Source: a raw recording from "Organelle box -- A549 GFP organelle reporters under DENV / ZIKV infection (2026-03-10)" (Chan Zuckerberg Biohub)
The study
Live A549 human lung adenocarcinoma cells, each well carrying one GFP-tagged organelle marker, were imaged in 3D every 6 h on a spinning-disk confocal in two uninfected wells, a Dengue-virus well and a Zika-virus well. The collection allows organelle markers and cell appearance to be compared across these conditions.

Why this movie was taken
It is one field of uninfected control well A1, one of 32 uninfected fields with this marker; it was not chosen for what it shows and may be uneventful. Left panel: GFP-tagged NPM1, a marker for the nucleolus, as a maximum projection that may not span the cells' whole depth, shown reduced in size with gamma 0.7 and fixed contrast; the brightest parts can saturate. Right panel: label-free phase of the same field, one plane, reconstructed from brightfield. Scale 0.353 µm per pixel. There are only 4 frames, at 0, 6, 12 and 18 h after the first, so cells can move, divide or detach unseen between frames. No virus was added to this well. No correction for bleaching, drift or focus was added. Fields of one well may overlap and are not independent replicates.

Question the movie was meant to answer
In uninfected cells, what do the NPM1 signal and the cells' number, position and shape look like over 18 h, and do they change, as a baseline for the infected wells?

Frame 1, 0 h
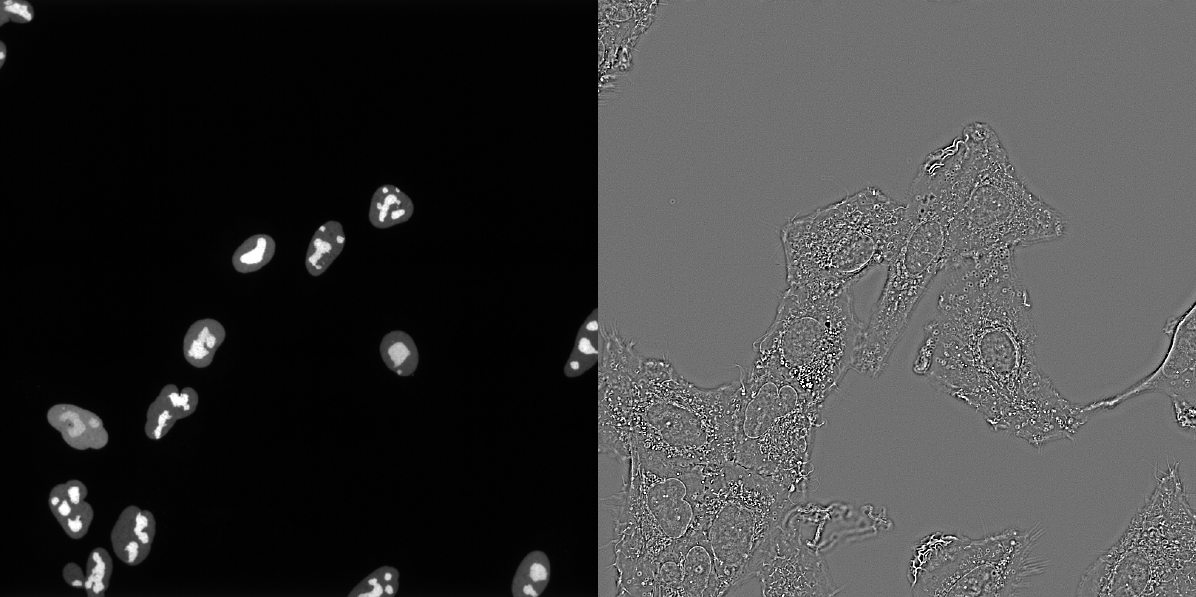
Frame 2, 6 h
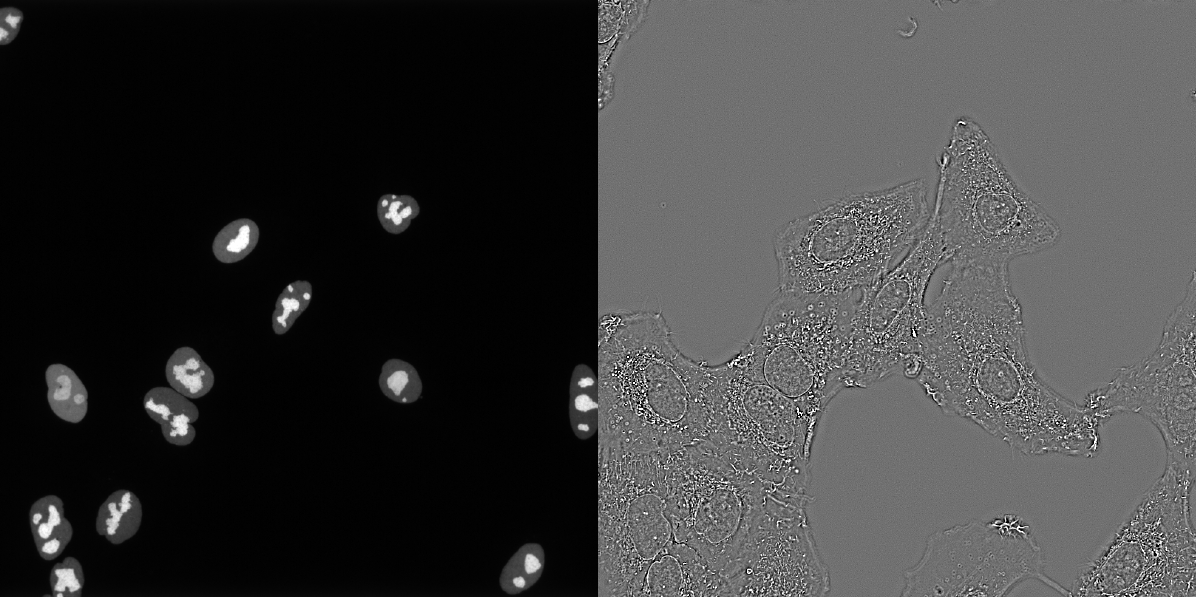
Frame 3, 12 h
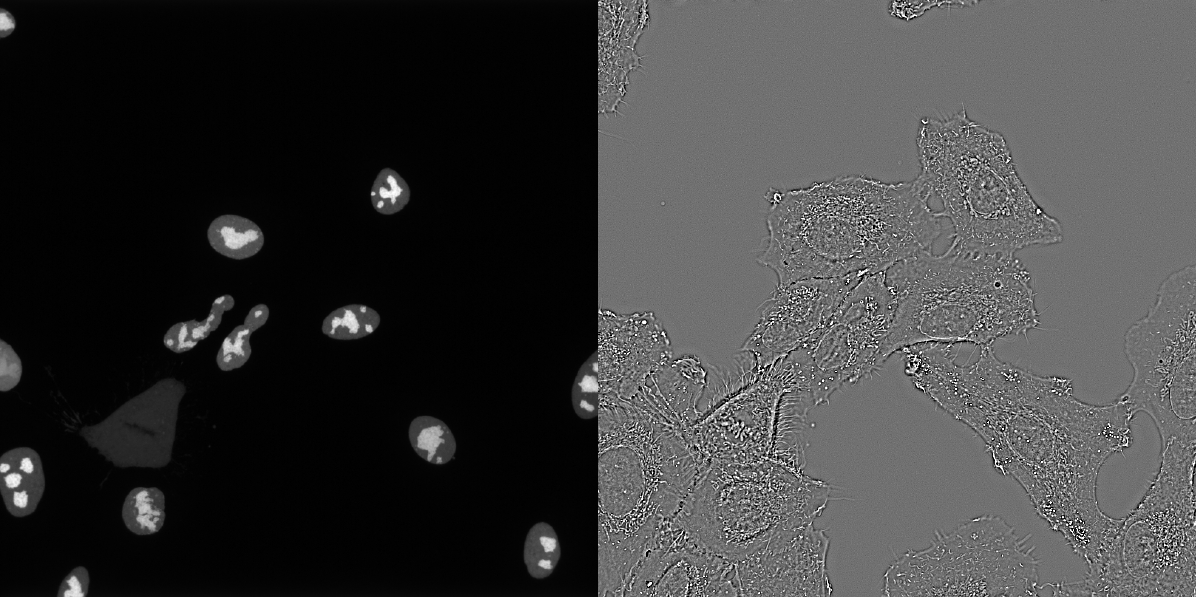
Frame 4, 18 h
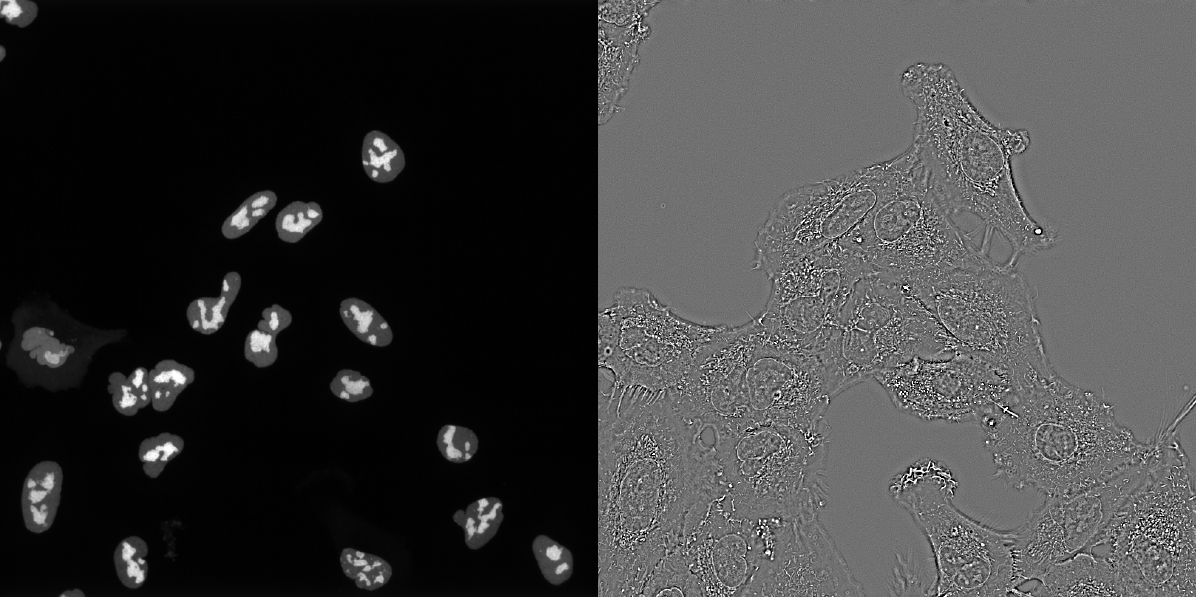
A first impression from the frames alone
Cytoplasmic NPM1 around a multilobed nucleus with weak nucleoli. Seen: NPM1 outlines the whole cell body, including a long protrusion. The nucleus is folded or multilobed, still brighter than the cytoplasm, and its nucleoli stand out weakly. The cell is spread, not rounded, and has no obvious matching sister. Known: NPM1 is imported after mitosis, and nuclear rupture can release nuclear proteins. Inference: a transient envelope leak, mitotic exit without cytokinesis (slippage), recent mitotic exit or stress could each explain it. The lack of an obvious sister makes failed division worth testing, but a sister could lie beyond the edge.

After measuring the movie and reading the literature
Nucleolar protein leaking from one lobed nucleus
In an uninfected lung cancer cell, a normally nuclear protein fills the cell body around a lobed nucleus in one frame, and images six hours apart cannot settle whether its nuclear envelope broke briefly or it had just divided with its sister out of view.

The decisive tests could not be run: no frames between 12 and 18 h, no DNA or lamin signal, no adjoining field. The cause is therefore undecided.

What is seen is one cell in one frame. NPM1 normally stays in the nucleus, mostly in nucleoli. At 18 h one of 17 nuclei is surrounded by cytoplasmic NPM1, about 30 on a linearised scale of 1000, against 1.8-5.9 around the others. The signal fills the cell outline seen in phase, and equally bright nuclei have dark surroundings, so glare is excluded. A maximum projection could superimpose cells, but the outline follows a single cell. The nucleus is lobed and about eight times brighter than the cytoplasm.

Weak nucleoli are not a sign of leak. They occur in 44 of 313 whole nuclei in six movies, and only 3 of those 44 pass the leak cut. A cell in the same corner had them at 0 and 6 h without leak; I infer, but cannot prove, that the 18 h cell is it or its daughter.

For interphase rupture: relative to 6 h, nucleoplasm fell by about a quarter, the nucleolar peak barely changed, and the nucleus shrank and wrinkled. A nucleus at the left edge lacks a comparable leak, whereas both members of three fresh pairs leak. One uninfected cell in well B1 shows that such events occur: its many-lobed nucleus keeps its arrangement in all four frames, yet leaks at 12 h, with some lobes emptied and others full, and is refilled at 18 h.

Against it: total signal is 0.79 of the presumed earlier cell, within the range of four known daughters (0.52-0.81), while the B1 rupture lost little. Nuclear signal equals that of a lobed nucleus after mitosis in another movie, and nucleolar area also fell. Fibres at the lower margin could be retraction fibres. My earlier comparison of nucleolar compactness did not survive a class-matched check and is withdrawn.

I put rupture at about 42%, division with an unseen sister at about 40%, and failed division at about 10%. The first reader's list of explanations was reasonable, but the lack of a sister does not support failed division.

No paper comes with the record. The nearest work I opened reviews spontaneous, repaired rupture in osteosarcoma and HeLa cells; recovery within about an hour and nuclear contraction are described in lamin A/C-deficient cells. No report with NPM1 or in A549 was found. What is new is only the setting. For the infected wells the lesson is practical: cytoplasmic NPM1 also appears without virus.

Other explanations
1. Ordinary mitotic exit / early G1, sister outside the frame or not traced (about 40%).
FOR: signal total and nuclear area both fit a daughter; retraction-like fibres; nucleus/cytoplasm ratio 8.2 is near a fresh pair's 9.0 and 12.8, which had cleared by the next frame. A daughter of the 12 h metaphase cell, about 124 px away, is possible but not traceable.
AGAINST: the only adjacent nucleus lacks a matching leak, based on a 4-px strip; nucleoli are not reticulate or speckled as in fresh daughters, but no freshly divided low-contrast pair was available as a matched control.
2. Mitotic exit without cytokinesis (about 10%).
FOR: a mitotic cell in DENV 14 is followed by a clover-shaped nucleus in about the same place.
AGAINST: that nucleus has no leak (ring 1.8); total signal and area are not raised here; no DNA content.
3. Stress export of NPM1, or a dying cell (about 6%). AGAINST: one cell, flat and spread, nucleolus still visible.
4. Artefact (about 2%). Glare is excluded by equally bright nuclei with dark surroundings. Maximum projection can superimpose an overlying cell, but the outline follows one phase outline around this nucleus.

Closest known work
- PMC7529418 (opened at passages), nearest: review of spontaneous nuclear membrane rupture; cites Vargas et al. for osteosarcoma and HeLa cells with abnormal nuclear shape, about 8% of osteosarcoma cells, most repaired. Same: nuclear reporter enters cytoplasm in cultured cancer cells. Differs: NLS reporter, other lines, video-rate follow-up. Left as new: only the setting (A549, NPM1) and, in one B1 cell, emptying of some lobes but not others.
- PMC4962089 (opened at passages): MEFs lacking lamin A/C; recovery halftimes about 13 and 67 min; nuclear contraction after severe ruptures. Same: leak with contraction, recovery well inside 6 h. Differs: engineered cells, NLS reporter.
- PMC11123513 (opened at passages): review linking envelope reassembly after mitosis and rupture repair.
- Vargas et al. 2012, PMC3342953: not openable; known only through the review.
- PMC11312075: search abstract only, NPM1 stress release.
Selective rupture of micronuclei is known from search abstracts, not opened.
No paper found with NPM1 as leak reporter or in A549; the search is limited to open papers.

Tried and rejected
- Signal total as test of division against rupture: 0.79 favours division against the single rupture control, but maximum projection is not a volume sum and controls are few.
- Compact nucleolus as evidence against early G1: first compared with high-contrast daughters (0.42-0.49). Against 44 low-contrast nuclei (median 0.24) the cell's 0.15 is merely low, and the class difference explains the earlier gap. Withdrawn as evidence.
- Automated lobe counting in B1 field 1: failed, returning 2-3 lobes where about eight or more are visible; the statement that lobes persist rests on images.
- Lobe-selective emptying in this cell: not found.
- Tracing the metaphase cell's daughters: ambiguous.
- Ring census misses the ZIKV 12 leak, so its counts are minimum counts.
- Could not be run: search for a sister in adjoining fields (none identifiable), DNA content, short-interval imaging.

